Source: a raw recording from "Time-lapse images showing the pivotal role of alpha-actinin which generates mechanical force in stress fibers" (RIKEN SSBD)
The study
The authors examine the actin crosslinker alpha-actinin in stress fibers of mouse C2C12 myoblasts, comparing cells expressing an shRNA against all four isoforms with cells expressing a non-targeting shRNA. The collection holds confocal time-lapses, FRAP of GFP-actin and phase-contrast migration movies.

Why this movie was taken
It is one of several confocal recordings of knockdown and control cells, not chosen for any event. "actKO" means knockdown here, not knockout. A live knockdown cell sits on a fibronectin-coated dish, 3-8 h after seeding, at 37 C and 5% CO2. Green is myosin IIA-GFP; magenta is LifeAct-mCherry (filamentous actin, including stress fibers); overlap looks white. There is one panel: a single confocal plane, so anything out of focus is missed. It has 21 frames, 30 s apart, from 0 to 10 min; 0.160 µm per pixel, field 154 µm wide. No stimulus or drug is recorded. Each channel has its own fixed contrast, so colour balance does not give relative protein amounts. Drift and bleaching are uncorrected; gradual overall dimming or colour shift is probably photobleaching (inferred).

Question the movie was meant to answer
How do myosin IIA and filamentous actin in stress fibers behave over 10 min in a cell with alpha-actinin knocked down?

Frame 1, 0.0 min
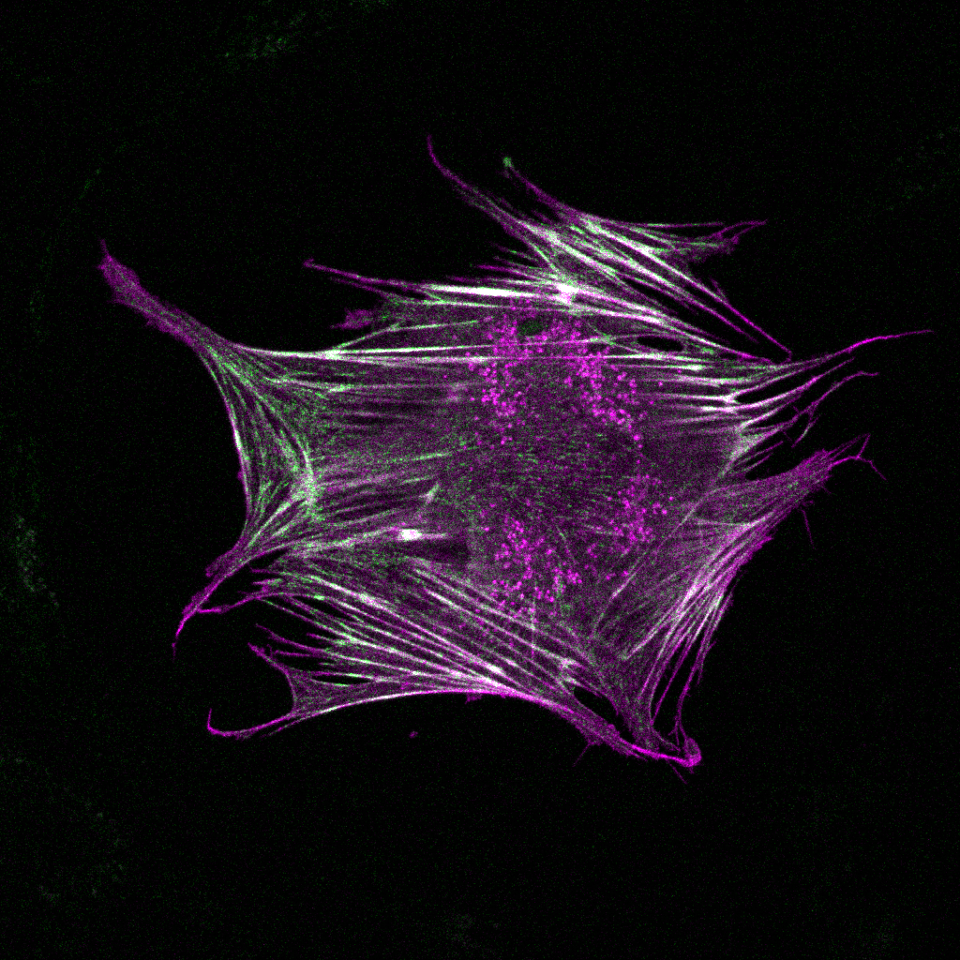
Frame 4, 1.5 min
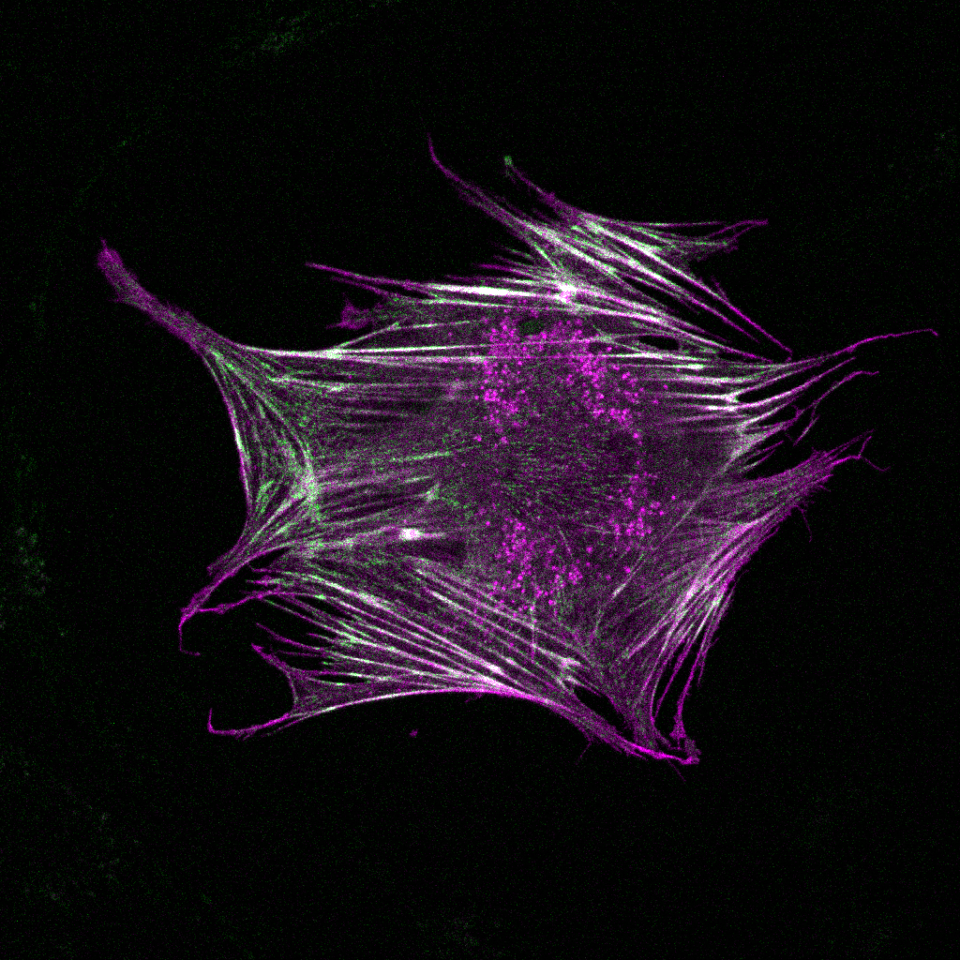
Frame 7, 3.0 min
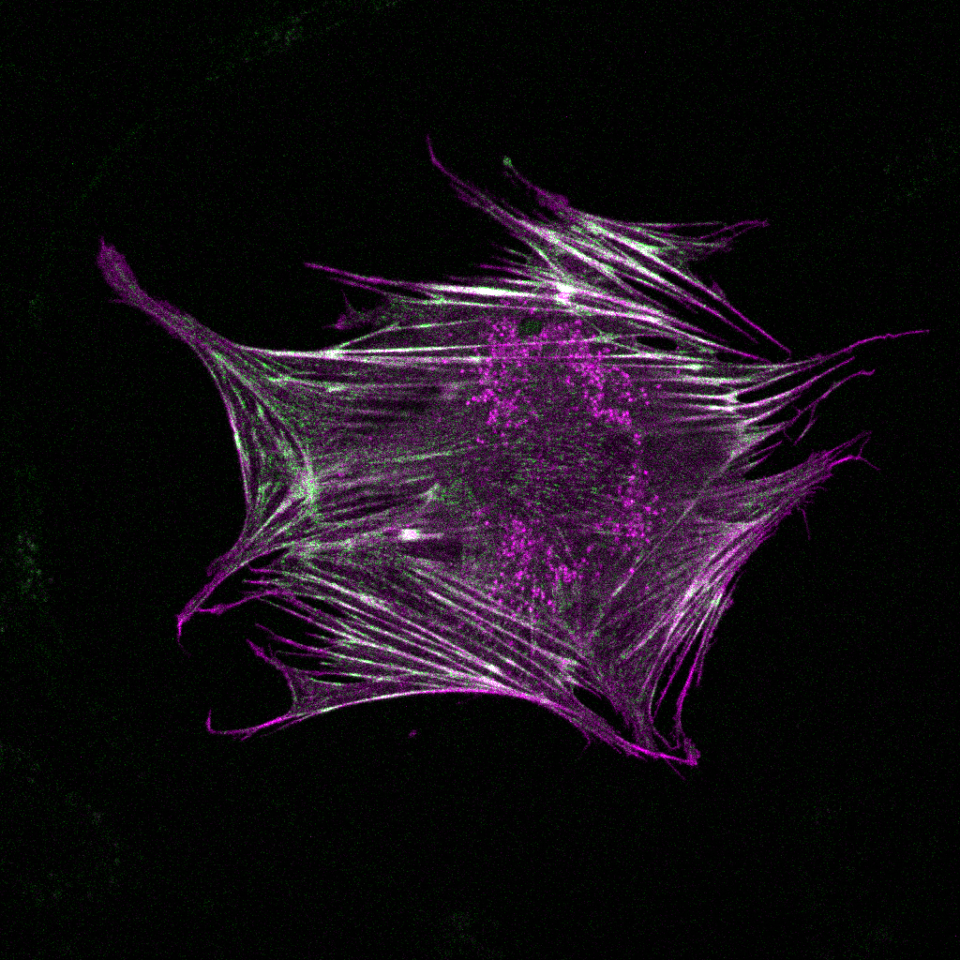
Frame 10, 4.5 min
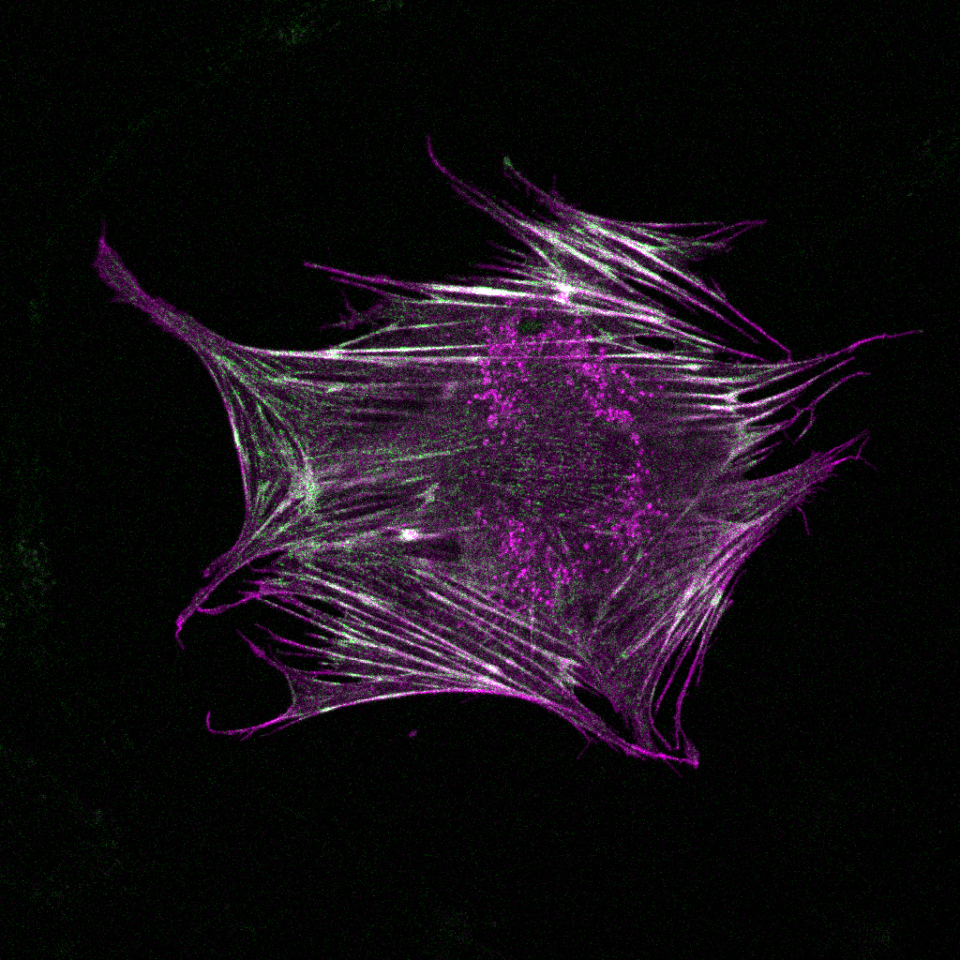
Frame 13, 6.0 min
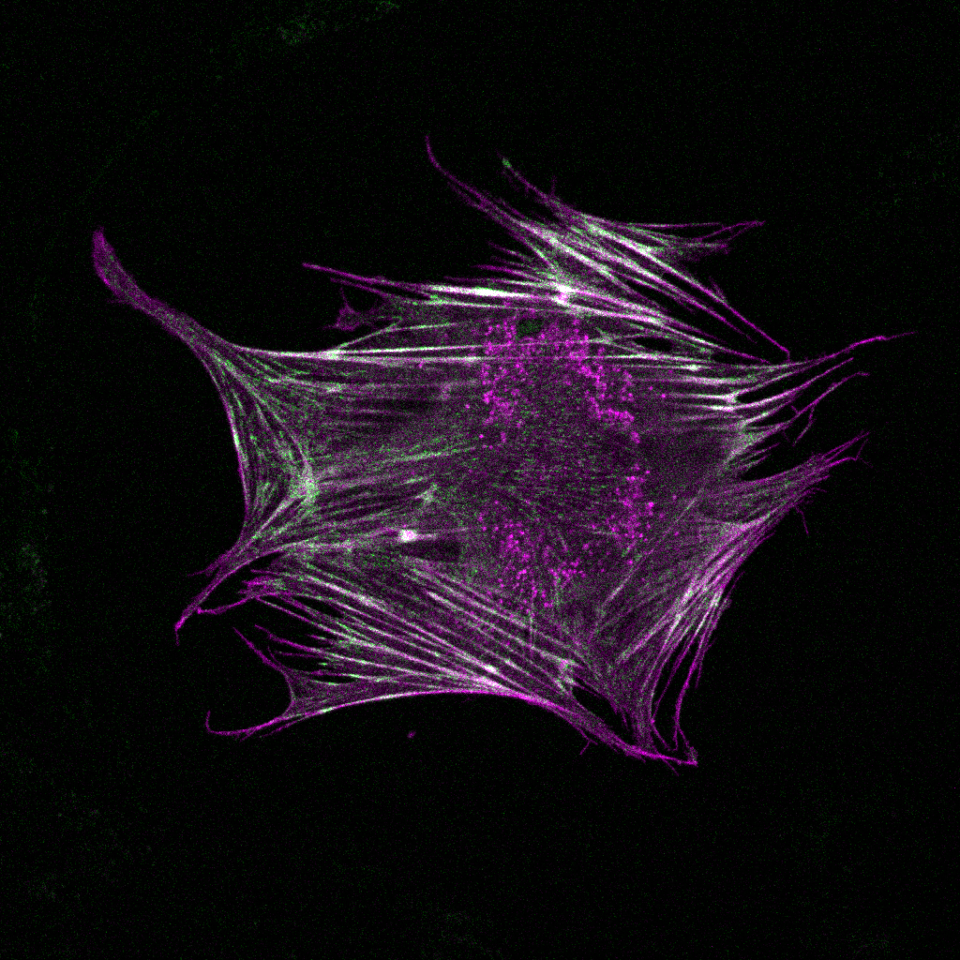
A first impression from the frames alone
A sharply bounded zone low in both actin and myosin persists beside the compacting clump. Seen: a dark wedge, low in both LifeAct and myosin IIA, lies against the clump on the side facing the cell center. It is present in every frame and does not visibly refill in 10 min, while the clump's head rounds up and its tail shortens. A fainter version may exist higher up, where a dark lens lies next to a diffuse LifeAct-rich blob between the upper horizontal bundles. Inference: the wedge could be the track left when a bundle or cortical patch detached and recoiled before recording, making the clump its collapsed remnant. If so, failure to refill would be notable, since cortical actin in many cells turns over within about a minute (known from other work). An indentation of the ventral surface or an organelle that excludes cortex is the main alternative. The notes describe the clump but not this zone.

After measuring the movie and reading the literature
Dark cortex gap beside clump slowly shrinks
In one alpha-actinin-depleted muscle precursor cell, a wedge poor in actin and myosin beside a bright clump stays dark inside for 10 minutes while its area shrinks by about a quarter; a smaller dark patch in one control cell shrinks faster and has no clump, so neither the clump nor the knockdown is shown to cause it.

The test that would decide this finding, whether membrane and cortex lie in the focal plane at the dark wedge, cannot be run on a single confocal plane. What follows concerns one wedge in one alpha-actinin-depleted C2C12 cell.

The wedge is real. In 21 of 21 frames it holds about half the LifeAct and a fifth to a third of the myosin of adjoining cortex, with an edge about 0.6 um wide. It is not a through-hole: most cell-free gaps in the same cell fall to 3-13% of surrounding actin. Averaging did not create it or its change: single frames show the same trend, and no frames are repeated.

The description needs two changes. First, the wedge shrinks. Its area falls by about a quarter at every threshold in both channels. Its right edge moves 1.3 um in about 5 min and then nearly stops; its left tip moves the other way. Movement of the nearby cortex explains part of the first and none of the second. The interior stays dark, though a slight myosin rise against two of three neighbours is not excluded. Second, the upper lens deepens while the wedge shrinks. The fall is strong in a fixed window and weaker when the lens is followed. Two zones in one cell therefore behave differently.

The first reader's idea, a bundle that snapped back and left this track, is untested. No break is recorded. If recoil were still opening the wedge it should grow as the clump retracts; it shrinks. No clump-wedge pair occurs in the five other movies.

A link to the knockdown is not supported. The one clearly comparable patch, among five other cells, is in a control. It starts as dark as the wedge, with no clump beside it, and shrinks by about 60% in the second half of the movie. Its core rises only from 0.14 to 0.34 of surrounding myosin, so it too mainly shrinks rather than fills; my first reading that it largely refilled was wrong. It is a third of the wedge's size, so the difference in speed, one against one, tells nothing about alpha-actinin.

I favour a local gap or thinning of ventral cortex between bundles (about 50%), then cortex lifted out of plane (about 30%); both are inference. The nearest paper I opened describes formin-deficient fibroblasts in which bundle rupture is followed by expansion of weakened cortex and then an aperture. What remains here is one zone that shrinks, with no rupture or aperture seen. The source paper could not be read, so it may already show this. I score it low.

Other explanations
1. Ventral indentation, or cortex lifted out of plane between bundles (about 30%). For: half the LifeAct remains; bounded by bundles. Against: edges about 0.6 um wide; neighbouring bundles sharp. Not excludable here.
2. Vacuole or organelle excluding cortex (about 10%). For: dark ovals in KD_5, a small dark body near (530, 325) in the main cell. Against: angular shape with a straight end.
3. Track of a bundle that broke and recoiled into the clump (about 7% as the specific cause). For: the wedge lies along the clump's tail; clump and tail retract left; the edge slows after about 5 min. Against: no break recorded; the wedge shrinks while the clump retracts; the lens deepens beside only a diffuse blob (ring maximum 1.3 of median, wedge 2.9); the ctrl_2 patch has no clump (ring maximum 1.3-1.6, wedge 2.2-3.7).
4. Drift, bleaching, saturation, averaging or display (under 3%). Ratios to same-frame neighbours, both channels and single frames agree. 
5. Knockdown effect: not supported. The only comparable patch elsewhere is in a control. The wedge shrinks about 22-25% and the control patch about 60%, but the control patch is a third the size, in another cell, at another magnification: 1 against 1, no inference.

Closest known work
NEAREST: PMC11524191 (opened, checks, passages): mDia1/3-knockout fibroblasts. Same: weakened cortex between thick stress fibers; rupture of bundles then local expansion of the area, with LifeAct and a membrane marker. Differs: formin loss, areas expand and open into macroapertures. Left as new here: one sharply bounded zone that shrinks over 10 min without an observed rupture or through-hole. That is a description of one case, not a mechanism.
PMC7877910 (opened, a check, passages): myosin pulses reorganise ventral cortex into cortical stress fibers in U2OS cells and MEFs. Same: cortex and bundles exchange material. Differs: no persistent depleted patch in the passages read. It cites Vignaud et al. 2020 (not opened).
PMC11347286 (opened, a check, passages): review; faster flow along fibers after alpha-actinin depletion. Differs: fibers, not cortex gaps.
PMC5988700 (title and opening only): rupture events in C2C12 cells under AFM indentation. Differs: imposed strain.

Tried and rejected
WITHDRAWN FROM MY FIRST VERSION: that the control patch 'largely refills'. That came from a heavily smoothed minimum (0.18 to 0.50 of ring myosin), which blurs a shrinking patch. With lighter smoothing the core reaches only 0.34 and the area falls 60%. Also withdrawn: that the wedge's myosin rise is only noise.
Automatic detection of zones dark in both channels also picked up cell-free gaps, so raw counts were not compared; control fields are smaller (about 730-810 um2 analysed against 2500-5200) and more saturated, which favours finding fewer patches there. Clump brightness rejected for saturation. Lens edge tracking was non-monotonic. The lens window was chosen after viewing, so its lowest-1% rank is not a significance test. Tracked areas in ctrl_3 and KD_5 leak into slits or reach the size limit.
PROCESSING: three-frame averages and smoothing were used for display and most tracking; single frames give the same shrinkage. The source is a single plane, not a projection, but is 8-bit compressed video, rescaled, gamma 0.8 undone approximately; ratios therefore carry that uncertainty.

